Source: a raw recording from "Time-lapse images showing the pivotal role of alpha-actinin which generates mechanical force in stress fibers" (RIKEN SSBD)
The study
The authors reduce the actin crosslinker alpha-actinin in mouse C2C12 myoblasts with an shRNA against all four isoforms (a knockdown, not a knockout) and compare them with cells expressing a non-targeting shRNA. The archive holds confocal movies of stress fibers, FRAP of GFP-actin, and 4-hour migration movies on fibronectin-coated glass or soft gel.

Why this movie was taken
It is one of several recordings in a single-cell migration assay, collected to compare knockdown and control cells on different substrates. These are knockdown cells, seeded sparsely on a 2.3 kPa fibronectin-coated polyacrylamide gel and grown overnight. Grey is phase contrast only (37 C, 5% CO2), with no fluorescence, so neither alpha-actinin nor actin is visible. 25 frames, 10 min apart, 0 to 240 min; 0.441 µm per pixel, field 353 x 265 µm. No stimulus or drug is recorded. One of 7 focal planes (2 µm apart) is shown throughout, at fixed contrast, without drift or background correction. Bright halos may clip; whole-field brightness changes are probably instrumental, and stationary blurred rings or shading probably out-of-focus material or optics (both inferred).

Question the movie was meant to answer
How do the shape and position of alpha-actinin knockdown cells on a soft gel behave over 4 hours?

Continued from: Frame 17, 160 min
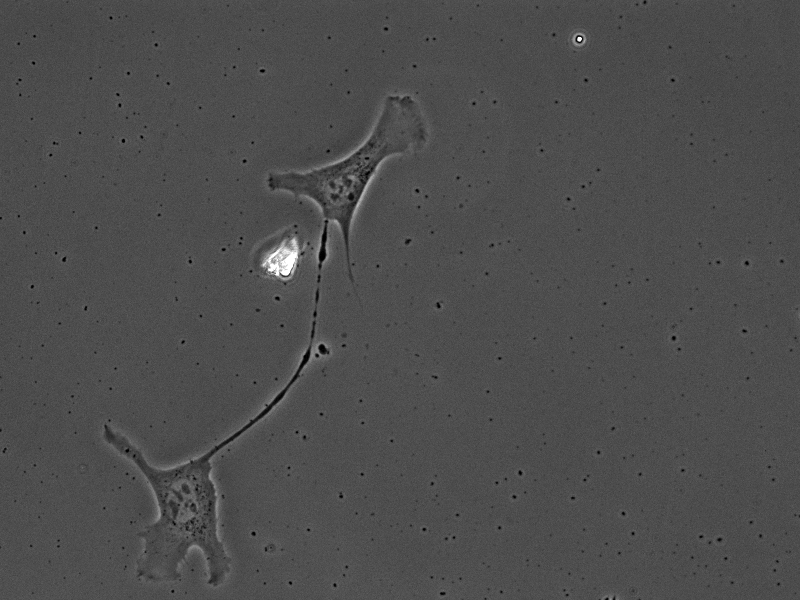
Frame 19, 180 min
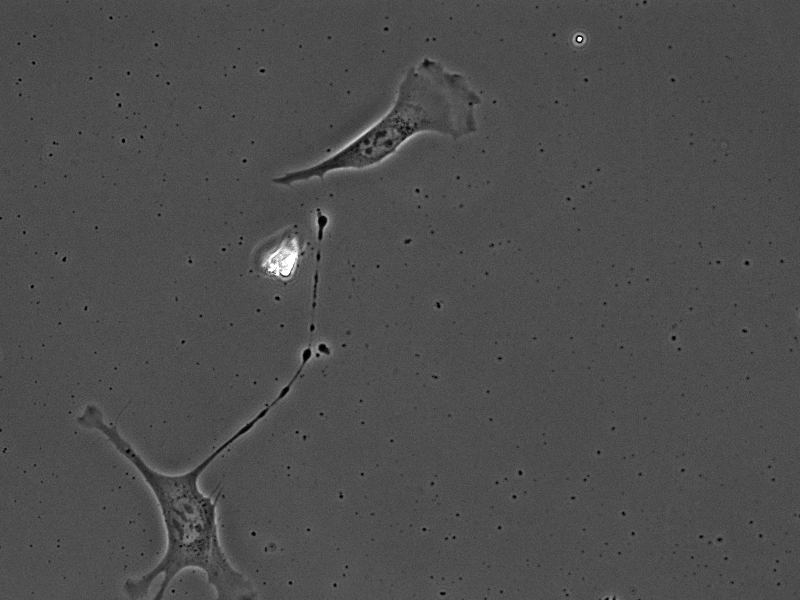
The daughters finally part, and the far one now crawls with a single clear front. It lost its thin tail, almost 40 µm long, by 170 min, and its fan has spread to roughly 37 µm, consistent with sustained Rac/Arp2/3-driven assembly. The nucleus moves about 27 µm toward the fan while the side arm, its tip fixed, becomes the trailing tail.

The link was still attached at 170 min, its spindle carried about 16-18 µm with the far daughter while the segment below thinned. It then came away at that daughter's margin, leaving a 15 µm gap. The spindle rounds into a terminal bulb and has drawn back only about 3 µm so far: either the shaft still grips the gel, or the break came shortly before this frame. The nearer daughter keeps the process. Late abscission, mechanical rupture, or loss of adhesion between already separate cells would look alike here; in other fibroblasts, traction alone can rupture a bridge between daughters (PMC5823655).

The nearer daughter stays multipolar: its arm extends another 13 µm to a small fan, and its lower prongs leave the field. Its nucleus shifts only about 9 µm, probably because the arms pull against each other.

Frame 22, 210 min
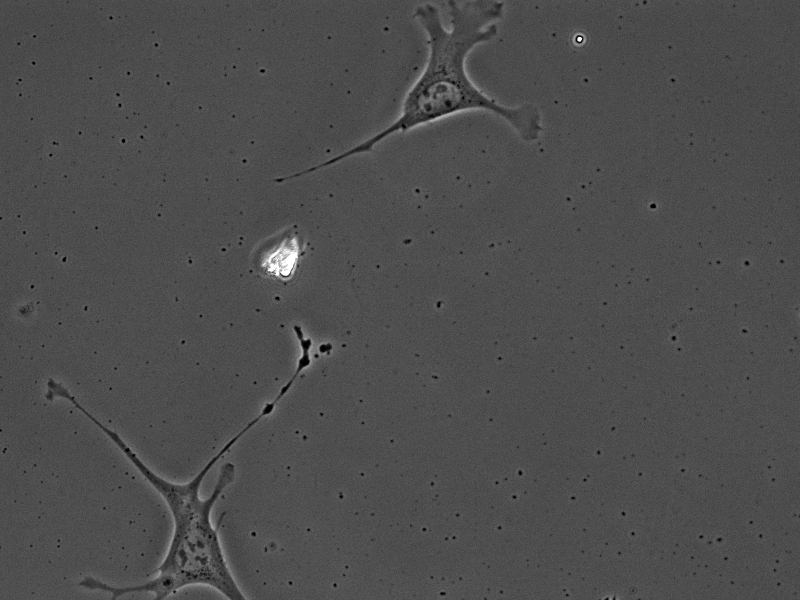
The far daughter keeps crawling, but its single front breaks into competing arms. By 190 min its fan had split in two; the side lobe then narrowed to an arm with a small terminal fan, while the upper lobe advanced to the field edge and became cleft. Its nucleus still moves about 31 µm, but its steps shorten from about 14 to 9 µm per frame as the arms diverge, and it becomes rounder, probably because tension is now shared among them. The anchored tail tip stays fixed as the tail is drawn thin.

The nearer daughter's severed process retracts in two phases: its bulb moves about 37 µm in the first 10 min, then only some 5-9 µm per frame. What remains beyond the old bend is a short kinked stub about 13 µm long. The swelling at the bend has hardly moved, so attachment there is probably strong, whereas the shaft above it gripped the gel weakly or not at all.

This daughter remains multipolar: two arms each extend about 20 µm, and a spike beside the process grows into a blunt arm.

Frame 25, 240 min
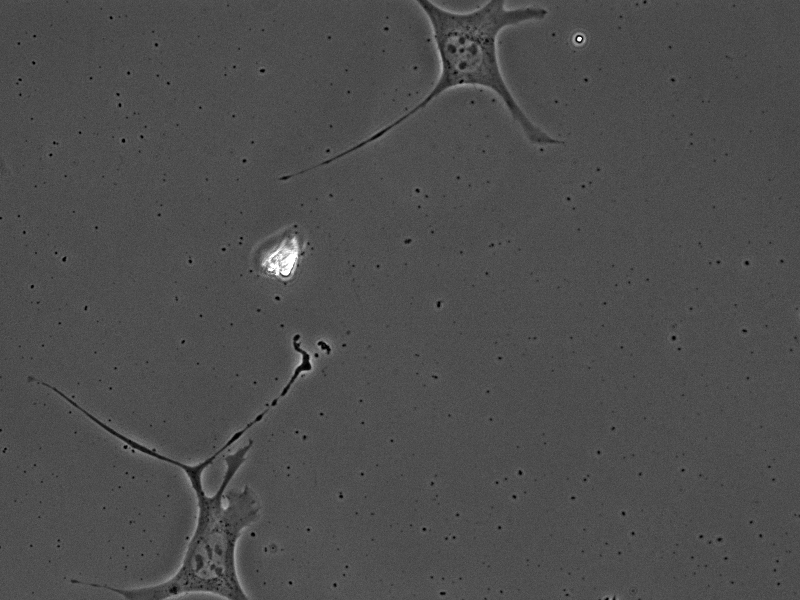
The far daughter still advances, but its tethers increasingly oppose it. Its nucleus moves about 12, 8, then 5 µm per frame while the tail stretches from about 59 to 83 µm over a fixed tip. The side arm's fan collapses by 220 min into a second anchored process, so that arm now trails rather than competes. The front has left the field, so weaker protrusion there could also explain the slowing.

The nearer daughter stays multipolar, its nucleus moving only about 8 µm. Fans on two arms collapse to thin tips, while a flank protrusion spreads into a ruffled lamella, probably through renewed Rac/Arp2/3-driven assembly.

Its severed process retracts to the old swelling, which holds, supporting strong attachment. The end then turns spiky and sends out a curled projection about 12 µm long, probably actin-driven, while a bead seems to travel toward the body.

Over 4 hours, these knockdown cells rounded, divided, respread and migrated, but polarity was unstable. That instability cannot simply be put down to alpha-actinin loss: a non-targeting control cell recorded on the same kind of gel also carried competing arms and reversed direction.

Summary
A C2C12 myoblast moves by pushing out actin-driven protrusions, gripping fibronectin and pulling with myosin. These machines can also be reorganised for division. Only the cell's shape is visible here; the molecular steps are inferred.

From 0 to 30 min, the alpha-actinin knockdown cell extended and withdrew several arms, while its nucleus moved only about 20 µm. By 50 min its arms had thinned and its nuclear outline had faded. At 60 min it was a sphere on one long tether, and by 70 min it had a cleavage furrow. The daughters respread from 80 to 90 min and crawled in opposite directions from 100 min, the nearer one along the inherited tether. A thin link joined them through 170 min and was gone by 180 min. The far daughter had a single front at about 180 min, but it split by 190 min and anchored tails then accompanied slowing. The nearer daughter stayed multipolar. At 240 min their nuclei were roughly 250 µm apart.

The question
The movie answers this partly. It shows clearly that these cells change shape throughout: multipolar (0-30 min), round (60 min), furrowed (70 min), elongated and briefly polarised (100 min), then branched with long thin tails (140-240 min). Position also changes: the mother moved little, whereas each daughter body travelled roughly 95-110 µm from 100 to 240 min, about 40-45 µm/h in net displacement. Fronts formed repeatedly but rarely lasted.

The movie cannot say what the knockdown causes. It follows one lineage, division interrupts the migration record, and parts of both daughters leave the field. Knockdown level, adhesions and forces are not visible. Two control recordings on the same kind of gel urge caution: one control cell swapped arms, moved about 50 µm by 130 min, then turned back to end about 24 µm from its start, and another rounded, divided (into three) and respread. Unstable fronts are therefore not unique to knockdown cells, and too few cells are seen here to compare rates.

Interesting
1. The division axis lay roughly along the surviving tether, which then became the nearer daughter's leading arm (60-100 min). In other cells, retraction fibres guide the spindle and daughters respread along them (PMC7614879). Reuse of the arm is well supported; guidance is uncertain. A control daughter and both daughters of another knockdown cell also flowed into inherited tethers, so reuse is not specific to knockdown. Test: laser-cut the tether before anaphase, with labelled spindles, on patterned fibronectin.

2. Mitosis looked brief. The nuclear outline had faded by 50 min, the cell was a sphere at 60 min, and a furrow was present by 70 min. Fading also came about one frame before rounding in another knockdown cell and in a control, so this order gives no sign of delayed rounding. Fading to furrow took about 20 min here, about 30 min in the other knockdown cell and about 40 min in the control, whose three-way division was abnormal. Confidence is low with one cell each at 10 min sampling. Test: image histone, a nuclear-envelope marker and myosin every minute in control, knockdown and rescued cells.

3. The link beaded between the daughters, and its severed end retracted to one site, then grew spikes and a curl (130-240 min). Beading and holding are clear. Pearling of a tense membrane tube is probable, though local differences in membrane composition can also make beads (PMC7018976); renewed actin assembly is probable. Test: label membrane, actin, paxillin and midbody, then sever links by laser.

